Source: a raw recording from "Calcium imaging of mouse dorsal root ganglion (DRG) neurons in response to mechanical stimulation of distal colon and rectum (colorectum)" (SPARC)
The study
The authors keep mouse colorectum, spinal nerves and dorsal root ganglia (DRGs, T12 to S1) connected in warm Krebs solution, stimulate the colorectum mechanically, then chemically, and map which DRG neurons respond.

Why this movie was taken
It is one of many recordings made to characterise colorectal sensory neurons and their locations. It shows the T12 ganglion of a male, 20-week mouse (zymosan group; treatment not detailed). VGLUT2 neurons express GCaMP6f, brighter when calcium rises. From the file name, the stimulus is probably graded colorectal distension (15 to 60 mmHg); onset times are not recorded. Only a small share of a ganglion's neurons serve the colon. Top: widefield fluorescence, reduced in size. Bottom: the same field, aligned, each spot's rise over baseline relative to its surroundings (black none, white 5%), lightly smoothed in space and time; one contrast throughout. It hides field-wide changes; focus shifts, movement or debris can light it up, and rings or crescents when tissue shifts are probably dust. 175 frames, about 35 s (timed from this mouse's other recordings), one kept in 12, so brief events can be missed. Scale not recorded. Not chosen for content; may be uneventful.

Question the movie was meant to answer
Do any neurons in this ganglion change calcium during the recording and, if so, where and when?

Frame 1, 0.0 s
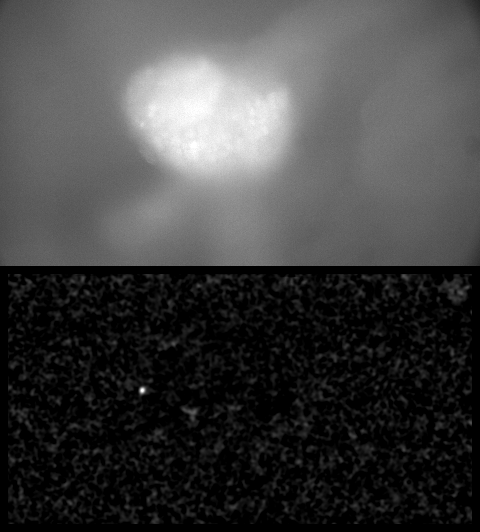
This dorsal root ganglion holds the cell bodies of sensory neurons whose peripheral axons run through spinal nerves to skin, muscle and viscera, and whose central axons enter the spinal cord. At T12 only a few would be expected to serve the colorectum. Stretching the gut wall opens mechanosensitive channels in their endings. Spikes then travel to the ganglion, where those that invade the soma open voltage-gated calcium channels, and GCaMP6f brightens in VGLUT2 neurons, a class that includes most DRG afferents. Distension, if that is the stimulus, should therefore pick out scattered single somata.

The ganglion is bright against its dim nerve trunks because reporter-filled somata are packed inside it; individual cells resolve mainly along its flanks and lower part. One cell-sized spot at the left margin, matching a small bright soma in the fluorescence view, is already well above its baseline. This neuron probably holds raised calcium from firing that began before the recording or at its very start, either spontaneous or evoked; debris cannot yet be excluded. Over the bright lower cell cluster lies a faint crescent with a short stem. The crescent is probably the edge of dust on the optics; the stem could be a weakly active soma, but one frame cannot show it. The other neurons show no distinct rise, though calcium shared across the whole ganglion would be hidden.

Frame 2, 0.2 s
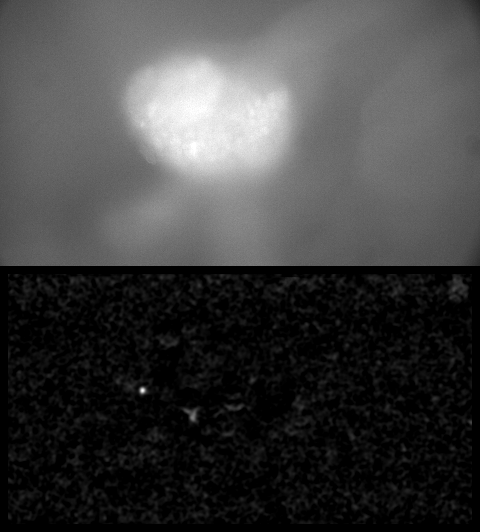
A second neuron, in the bright lower cluster, probably raises its calcium now. The stem of the patch nearly doubles within a fifth of a second and begins to look like a cell about 3 to 4% above its surroundings, while the crescent beside it changes little. A rise this fast suits one spike or a few in quick succession; in DRG somata imaged this way, GCaMP6f resolves single action potentials (PMC6513768). The thin crescents nearby are more likely dust edges than cell borders. With the ganglion holding still, tissue movement is a poor explanation, but a single step cannot settle it.

The marginal neuron keeps its raised calcium, with at most a slight easing. A fifth of a second is too short to separate continued firing from clearance of calcium that has already entered, and the smoothing in time also blurs fast changes. A later fall toward baseline would favour a calcium transient over debris.

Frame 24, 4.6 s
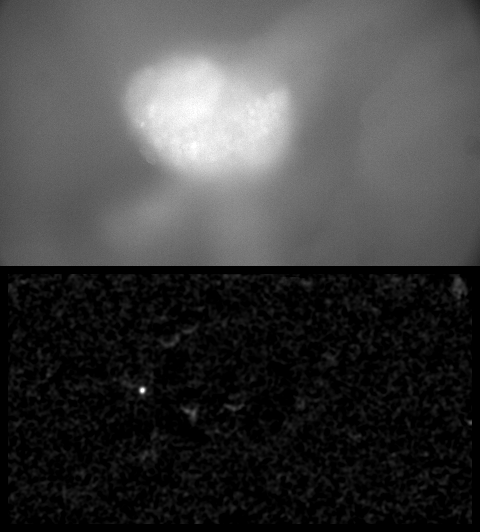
A neuron in the bright lower cluster fires rhythmically, giving separate calcium transients about 1.6 s apart. Its soma, at the foot of the branched patch, peaks at 0.2, 1.8 to 2.0 and 3.4 to 3.6 s, each time about 3% above its surroundings, falls to near baseline in between, and starts to rise again by 4.6 s. Each transient climbs within about 0.4 s and decays over roughly a second, as expected if one or a few spikes load the soma and pumps then clear it. The ganglion does not move in step, and the brightest cell core beside it stays flat, so movement cannot explain the rhythm. Regular firing at about 0.6 per second, with no sign of an outside trigger, is probably spontaneous.

The marginal neuron's calcium instead stays raised and fluctuates: it dips at 0.8 to 1.6 s, then climbs to its strongest at about 3.8 s, roughly 9% above its surroundings, and remains high at 4.6 s. It probably keeps firing at a varying rate too high for its transients to separate. The two neurons do not rise and fall together, so each seems to follow its own spikes.

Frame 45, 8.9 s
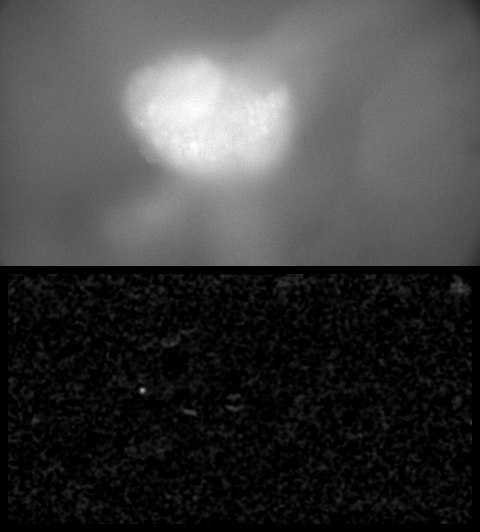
The rhythmic neuron in the lower cluster gives its fourth and largest calcium transient, then falls silent. Its soma rises on schedule by 4.8 s, steps up again to nearly 5% above its surroundings at 5.2 to 5.4 s, and is close to baseline by 6.8 s, with no further transient by 8.9 s. Two or more spikes close together would give this larger load.

At 5.0 s the whole ganglion shifts abruptly, by about a tenth of a soma's width, and settles in a new position by about 6 s. The first displacement also comes at 5.0 s in two other recordings of this ganglion, so the stimulus probably begins here and tugs on the attached nerves. The rhythmic firing therefore predates it; whether the extra rise at 5.2 s and the silence afterwards are effects of it is a guess. The transient decays after the ganglion has moved, so the shift alone does not explain it.

The marginal neuron was also active beforehand. Its calcium stays high to 5.2 s, dips around 6.4 s, recovers to 7.6 s and has fallen by nearly half at 8.9 s, as expected of firing in irregular bouts. It shows no clear step at 5.0 s, so nothing ties it to the stimulus.

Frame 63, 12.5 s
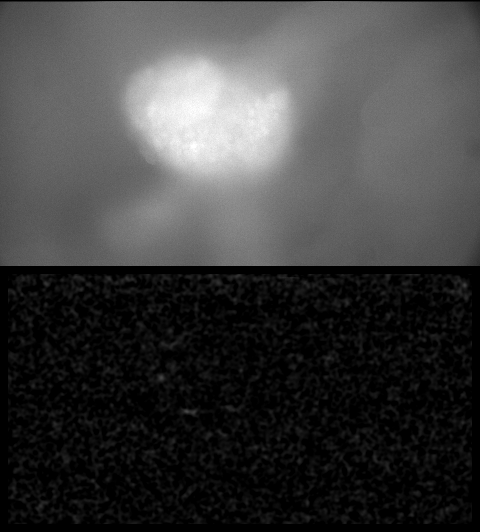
The marginal neuron's calcium now falls almost to baseline for the first time, as expected if its firing stopped and pumps and mitochondria cleared the load. Its signal declines from 8.9 s, is faint by 10.7 s and is nearly in the noise by 11.9 s. A decline over two to three seconds is slower than the clearance seen in the rhythmic neuron, so a few last spikes probably slowed it. The ganglion barely moves during the fall, which strengthens the case for a calcium signal over debris or defocus. The rhythmic neuron stays silent.

A second cell-sized signal appears slightly deeper in the same flank, faint at 10.1 s and clearer from 11.3 to 12.5 s. Both spots coexist at 11.3 s, so this is not the first one drifting. It may be another neuron starting to fire weakly, but its rise is small and still tentative.

A third source, farther in, gives a first faint rise of about 1% at 11.9 to 12.1 s, perhaps from a spike or two. It comes as the ganglion shifts slightly again, at about 11.7 to 12.3 s, which could be a change in the stimulus pulling on the tissue. The pairing in time is suggestive, no more.

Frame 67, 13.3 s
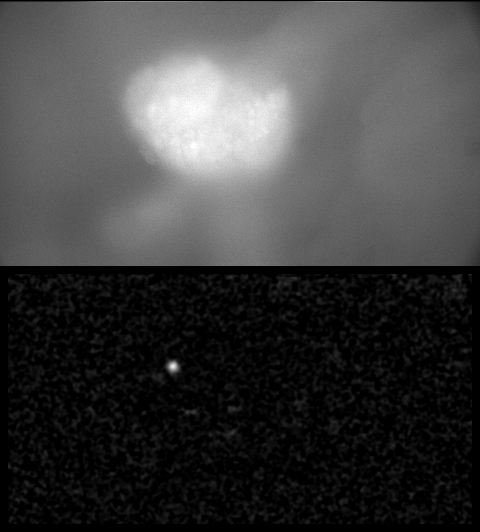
The neuron farther into the left flank than the weak second signal now makes a strong calcium rise, the clearest response so far. Its soma has been faintly raised since 11.9 s, then climbs steeply from 12.5 s, and reaches nearly 5% above its surroundings at 13.3 s with no plateau yet. A single spike usually brings GCaMP6f to its peak within a few tenths of a second, so the continued climb probably reflects a burst whose spikes load calcium faster than the soma clears it, although smoothing in time stretches the rise. A few early spikes probably preceded the burst.

The signal stays round and fixed. The ganglion's small shift is mostly over as the steep rise begins, and no other soma brightens with it, so movement is a poor explanation. The onset just after that shift would suit a mechanosensory afferent recruited by a stimulus step, but spontaneous firing would look the same.

The weak second signal coexists with it at 12.7 s, so they are separate sources, then fades almost into noise; its identity as a neuron remains unproven.

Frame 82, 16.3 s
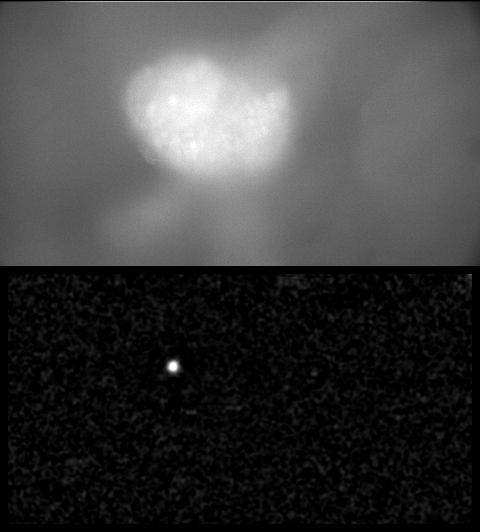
The strongly responding neuron completes its rise and then holds its calcium high, as expected if it keeps firing so that entry through voltage-gated channels balances pumping and mitochondrial uptake. Its signal passes the 5% display ceiling by about 13.7 s; the fluorescence view shows it levelling off at roughly 7% above its surroundings from about 14.3 s and holding there to 16.3 s. Two seconds without an evident fall makes one short burst less likely, although a heavy calcium load cleared slowly could contribute. Haze from neighbouring cells in widefield probably makes the true rise larger than it appears.

Sustained firing would suit a slowly adapting afferent during held distension, but spontaneous discharge is not excluded.

The first marginal neuron fires briefly again. At exactly its earlier position a small signal rises from 14.1 s, peaks near 14.5 s at about a quarter of its earlier strength, and fades by about 16 s, as a few spikes would produce. The strong cell's weak neighbour only flickers near noise. Activity therefore stays in a few single somata rather than spreading through the ganglion.

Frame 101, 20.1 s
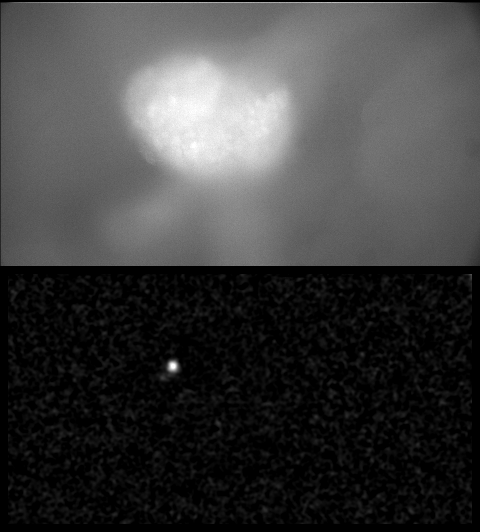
The strongly responding neuron still holds high calcium, now more than six seconds after its rise, but the level is starting to ease. Its centre stays above the display ceiling throughout, while the area above it shrinks a little by 20.1 s. Since a single load would usually have largely cleared by now, continued firing at a slowly falling rate is the likeliest explanation. Such slow adaptation would suit a stretch-sensitive afferent under held distension, though spontaneous firing would look similar.

A weak signal appears beside this soma, on its outer, lower side, probably where the tentative second neuron lay earlier. It is hinted at by 16.9 s, clear from 17.5 to 19.5 s, and fainter at 20.1 s. Its persistence on one side as the brighter cell holds or eases favours a separate, weakly active or deeper neuron over scattered light, but slight tissue shift could contribute: a brief extension also appears on the opposite side at 18.1 s. The marginal neuron remains quiet.

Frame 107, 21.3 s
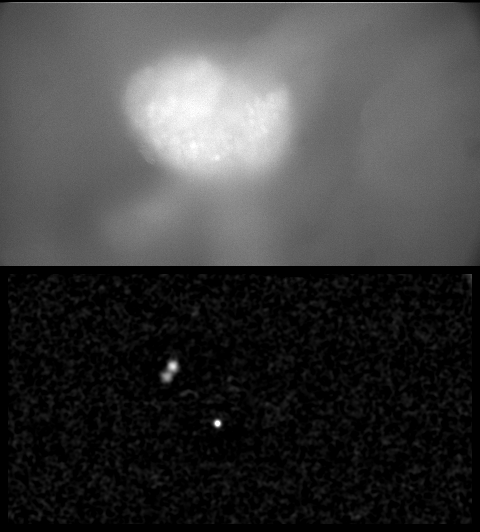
Two more neurons now raise their calcium within about a second, so three somata are active together. The strong cell's outer neighbour brightens steeply from 20.3 s and levels off near 20.9 s, while the strong cell eases to just below the display ceiling. Their opposite trends confirm a separate source, although each cell's glow slightly lowers the other's measured rise. This soma lies slightly inward of the weak signal seen there since about 17 s, so that signal may have come partly from another cell.

Near the ganglion's lower edge, a third neuron rises weakly from 20.1 s, then steeply after 20.7 s, reaching the ceiling by 21.3 s. A few spikes probably gave way to a burst. Its small, sharp soma also emerges in the fluorescence view, suggesting a cell near the focal plane. The ganglion holds still throughout, so movement is a poor explanation.

Near-synchronous onsets could reflect a pressure step recruiting higher-threshold afferents, but no fresh tug of the tissue accompanies them, and chance remains possible. Gap-junction coupling through satellite glia, increased in inflamed DRGs (PMC4602093), might link the adjacent pair, though the neighbour's steep rise lags by nearly eight seconds.

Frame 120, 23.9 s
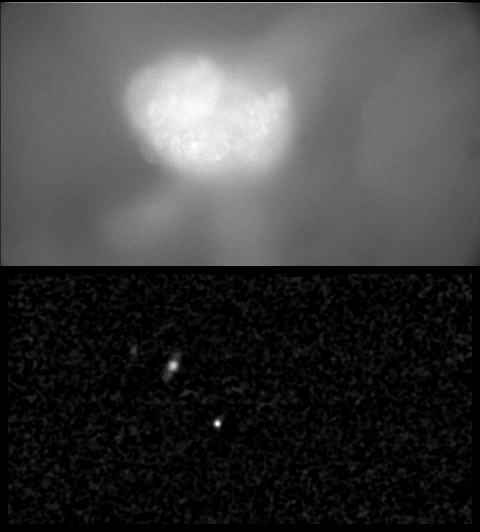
The three active neurons now go separate ways, as expected if each soma's calcium follows its own firing. The neighbour's response is already ending: its signal falls gradually from 21.3 s to a faint trace at 23.9 s, probably because its spiking slowed or stopped and pumps cleared the load. The strongly responding cell beside it eases only slightly and still holds high calcium ten seconds after its rise, consistent with continued, adapting discharge. This mismatch gives little support to tight coupling between the pair.

The neuron near the lower edge peaks at about 21.5 s, roughly 10% above its surroundings in the fluorescence view, and has fallen unevenly to about 6% by 23.9 s, a decline the display ceiling partly hides. If one pressure step recruited both later cells, they adapted at different rates; independent firing remains possible.

A faint extension on the strong cell's far side recurs from 22.1 s. It could be another weakly active neuron or dust beside the soma. A very faint spot appears high on the left flank at 23.7 to 23.9 s. It lies several soma widths above the first marginal neuron, so it is a different source, and too brief to call firing.

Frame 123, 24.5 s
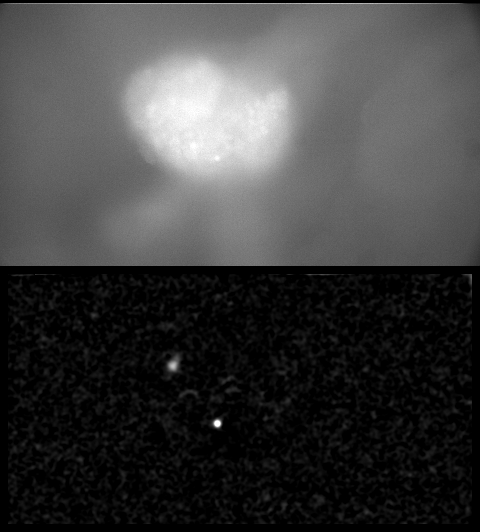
The neuron near the lower edge fires a second burst before its first calcium load has cleared. Its signal stops falling and climbs again from 24.1 s, and by 24.5 s a broader part of it is above the display ceiling; in the fluorescence view it nearly doubles, from about 6% to 11% above its surroundings. Repeated bursts on raised calcium suit irregular discharge better than steady adaptation. The ganglion also starts to shift at about 24.5 s, but the rise is already under way by then and the soma stays round and in place, so movement is not its cause. The shift could mark another change in the stimulus, yet the burst precedes it.

The strongly responding neuron only eases, and its outer neighbour falls almost into noise, so neither shares the renewed rise. The extension on the strong cell's far side grows little, and cannot be called another neuron. The faint spot high on the left flank has sunk back into noise by 24.5 s, which leaves it unproven.

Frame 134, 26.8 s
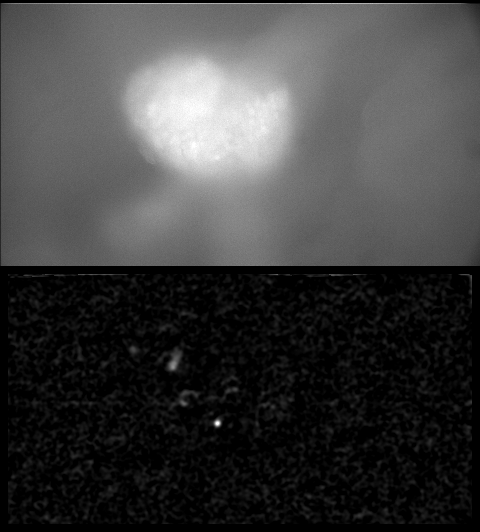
Calcium is now falling in the strongly responding neuron, which suggests its discharge is slowing enough for pumps and mitochondria to overtake entry. Its peak drops from roughly 4% to nearer 3% above its surroundings by 26.8 s, still raised 14 seconds after onset. The lower-edge neuron reaches its highest calcium, about 12% in the fluorescence view, at 25.1 s and is above the display ceiling until about 26.6 s, then dims, as expected if that burst has ended.

High on the left flank, the faint source of 23.9 s returns more strongly. It rises from 24.9 s, dips at about 25.4 s, is clearest at 25.7 to 25.9 s, at about 3%, and then fades. Repeated small rises at one place suit another neuron firing a few spikes at a time. It lies well above the first marginal neuron, which stays quiet. The ganglion shifts at 24.5 to 25.3 s but is nearly still during the strongest rise, so movement alone does not explain it.

The strong cell's far-side extension persists as that cell falls, so scattered light from it is a poor explanation; an adjacent soma or a dust edge remains possible. The arc in the lower cluster curls into a partial ring from 26.4 s, as dust does when aligned tissue moves beneath it.

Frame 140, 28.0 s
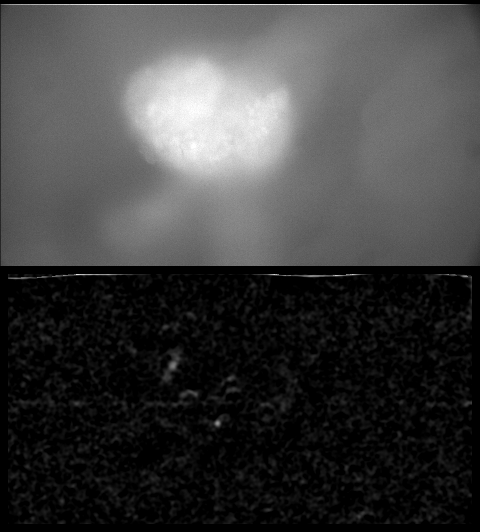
The lower-edge neuron is clearing its second calcium load, as expected if its burst has ended and pumps and mitochondria now outpace entry. Its signal falls from the display ceiling at 26.8 s to perhaps half of it by 28.0 s. The strongly responding neuron eases further but stays raised about 15 seconds after onset, so weak firing may continue.

The source high on the left flank probably fires another brief bout: it is strongest near 27.0 to 27.2 s, then sinks toward noise by 28.0 s. This fourth weak rise since 23.9 s fits irregular, low-rate discharge in one neuron, distinct from the first marginal neuron, which remains quiet.

The strong cell's outer neighbour reappears from 27.2 s, at the same place as its earlier response, to about 2% at 27.8 s, while the far-side extension weakens slightly. A second, smaller bout of firing would explain this. The ganglion shifts by a small step at about 27.0 to 27.6 s, so movement could contribute, though it would not be expected to brighten one soma for longer than the step itself. The crescents that sharpen at the same time are probably dust. The extension's identity as a neuron remains unproven.

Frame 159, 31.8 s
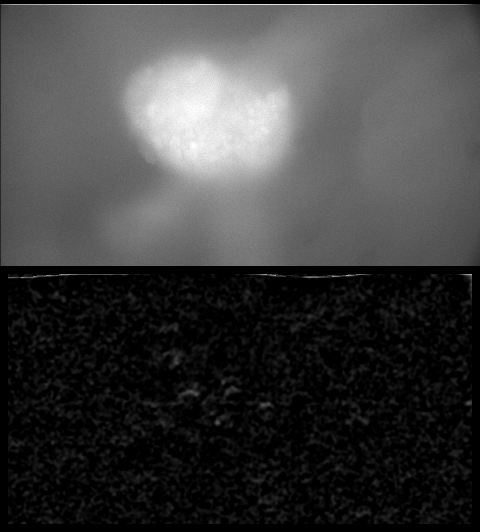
The strongly responding neuron has now nearly cleared its calcium, so its long discharge has probably stopped or become sparse. Its signal declines gradually from 28.0 s and is within about 1% of baseline by 31.8 s, some 19 s after onset. The slow tail suggests firing tapered off rather than ending abruptly, although slow mitochondrial calcium release could prolong it. The ganglion keeps its displaced position, so nothing shows that a held distension was removed; adaptation is at least as likely.

Its outer neighbour stays weakly raised to about 30.2 s, then falls to baseline. The far-side extension outlasts it and is still faintly present at 31.8 s, which argues against scattered light from the strong cell; a separate weakly active soma or a dust edge remains possible.

The lower-edge neuron nearly clears by 29.6 s, then gives one more small transient: it jumps to about 4% at 30.0 s and decays over the next second, as a spike or two would produce. The ganglion is still at that moment, so focus is an unlikely cause.

A faint signal also begins beside the arc in the lower cluster from about 31 s, too weak yet to judge. The left-flank source and the first marginal neuron show no response.

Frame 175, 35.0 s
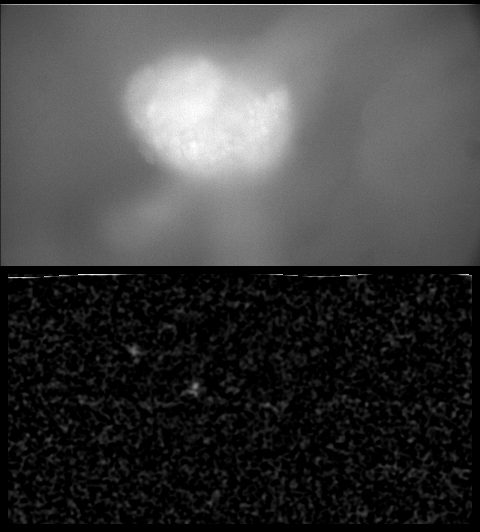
Two sources brighten as the recording ends, so the ganglion's activity is not simply subsiding. In the lower cluster, a compact, soma-like signal grows beside the persistent arc, reaches about 3% by 34.0 s and then roughly holds. The ganglion is still and the other arcs do not grow with it, so a neuron slowly loading calcium over about three seconds is more likely than movement. The arc still touches it at 35.0 s, but in another recording of this ganglion, during flow along the colorectal lining, a cell at the same place brightens just as slowly, which supports a neuron.

High on the left flank, a cell-sized signal appears at 34.2 s and strengthens to 34.8 s. It sits where the source of 23.9 to 27.2 s lay, so the same neuron is probably firing another bout; the first marginal neuron, lower down the flank, stays silent. Noise is higher in the last frame, but both signals precede it.

The strongly responding neuron is near baseline, the far-side extension weakens, and the lower-edge neuron is close to noise. These staggered responses show that a few neurons do change calcium, without establishing that they serve the colon or answered distension.

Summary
Sensory neurons in this ganglion carry signals from peripheral endings to the spinal cord. Spikes that invade a soma open calcium channels, GCaMP6f brightens, and pumps and mitochondria then clear the load. Activity stayed confined to a few somata at staggered times.

Two neurons were active from the start. A marginal one fluctuated from 0 s, was near baseline by 11.9 s and returned weakly at 14.1 to 16 s. One in the bright lower cluster gave four regular transients about 1.6 s apart, the last and largest at 5.2 to 5.4 s, then fell silent. A deeper neuron rose faintly from 11.9 s and steeply from 12.5 s, held high calcium to about 19 s and had nearly cleared by 32 s. Its outer neighbour responded from 20.3 s and again, weakly, from 27.2 s. A lower-edge neuron fired from 20.1 s, burst again at 24.1 s and gave a small transient at 30.0 s. A source high on the left flank, distinct from the marginal neuron, flickered from 23.7 to 28 s and returned at 34.2 s. A lower-cluster source rose slowly from 31 s. Several crescents are probably dust.

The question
Yes: the movie answers whether, where and when. Five neurons are convincing: the marginal, the rhythmic lower-cluster, the deeper left-flank, its neighbour and the lower-edge one. The marginal neuron's site is also active in this ganglion's shear-flow recording, and the neighbour's in its other distension recording. The upper left-flank source and the late lower-cluster source are probable; the latter's site also rises slowly in the shear recording. The far-side extension and the faint early signal beside the deeper neuron are unresolved.

The ganglion shifts abruptly at 5.0 s, as it does in both other recordings of it that were compared, so stimulation probably began then. Activity before 5.0 s was therefore not evoked by it. Later shifts at about 12, 18, 24.5 and 27 s may be pressure changes, but this is unconfirmed. Nothing shows that any neuron serves the colon. Field-wide or deep responses could be missed.

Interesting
1. The rhythmic neuron fired about 0.6 times a second before the probable stimulus and stopped within two seconds of it. The rhythm is secure; its cause, and any link between the stop and the stimulus, is a guess. Longer unstimulated recordings, at the full frame rate, would show whether it is spontaneous.

2. The deeper neuron's calcium stayed raised for about 19 s, starting as the ganglion shifted at about 12 s. Neither it nor the lower-edge neuron responds in the shear-flow recording at this layer. That pattern suits muscular afferents, which answer distension but not shear (PMC6513768), although these are uncommon in the splanchnic pathway and adapt faster than pelvic ones (PMC6288476). Confidence is low without pressure logs; repeated steps and colon tracing would test it.

3. The deeper neuron and its neighbour lie side by side, yet their steep rises come nearly eight seconds apart and fall differently. Independent inputs are likelier than tight coupling through satellite glia; confidence is moderate. A gap-junction blocker such as carbenoxolone, with its off-target effects controlled, would test coupling.

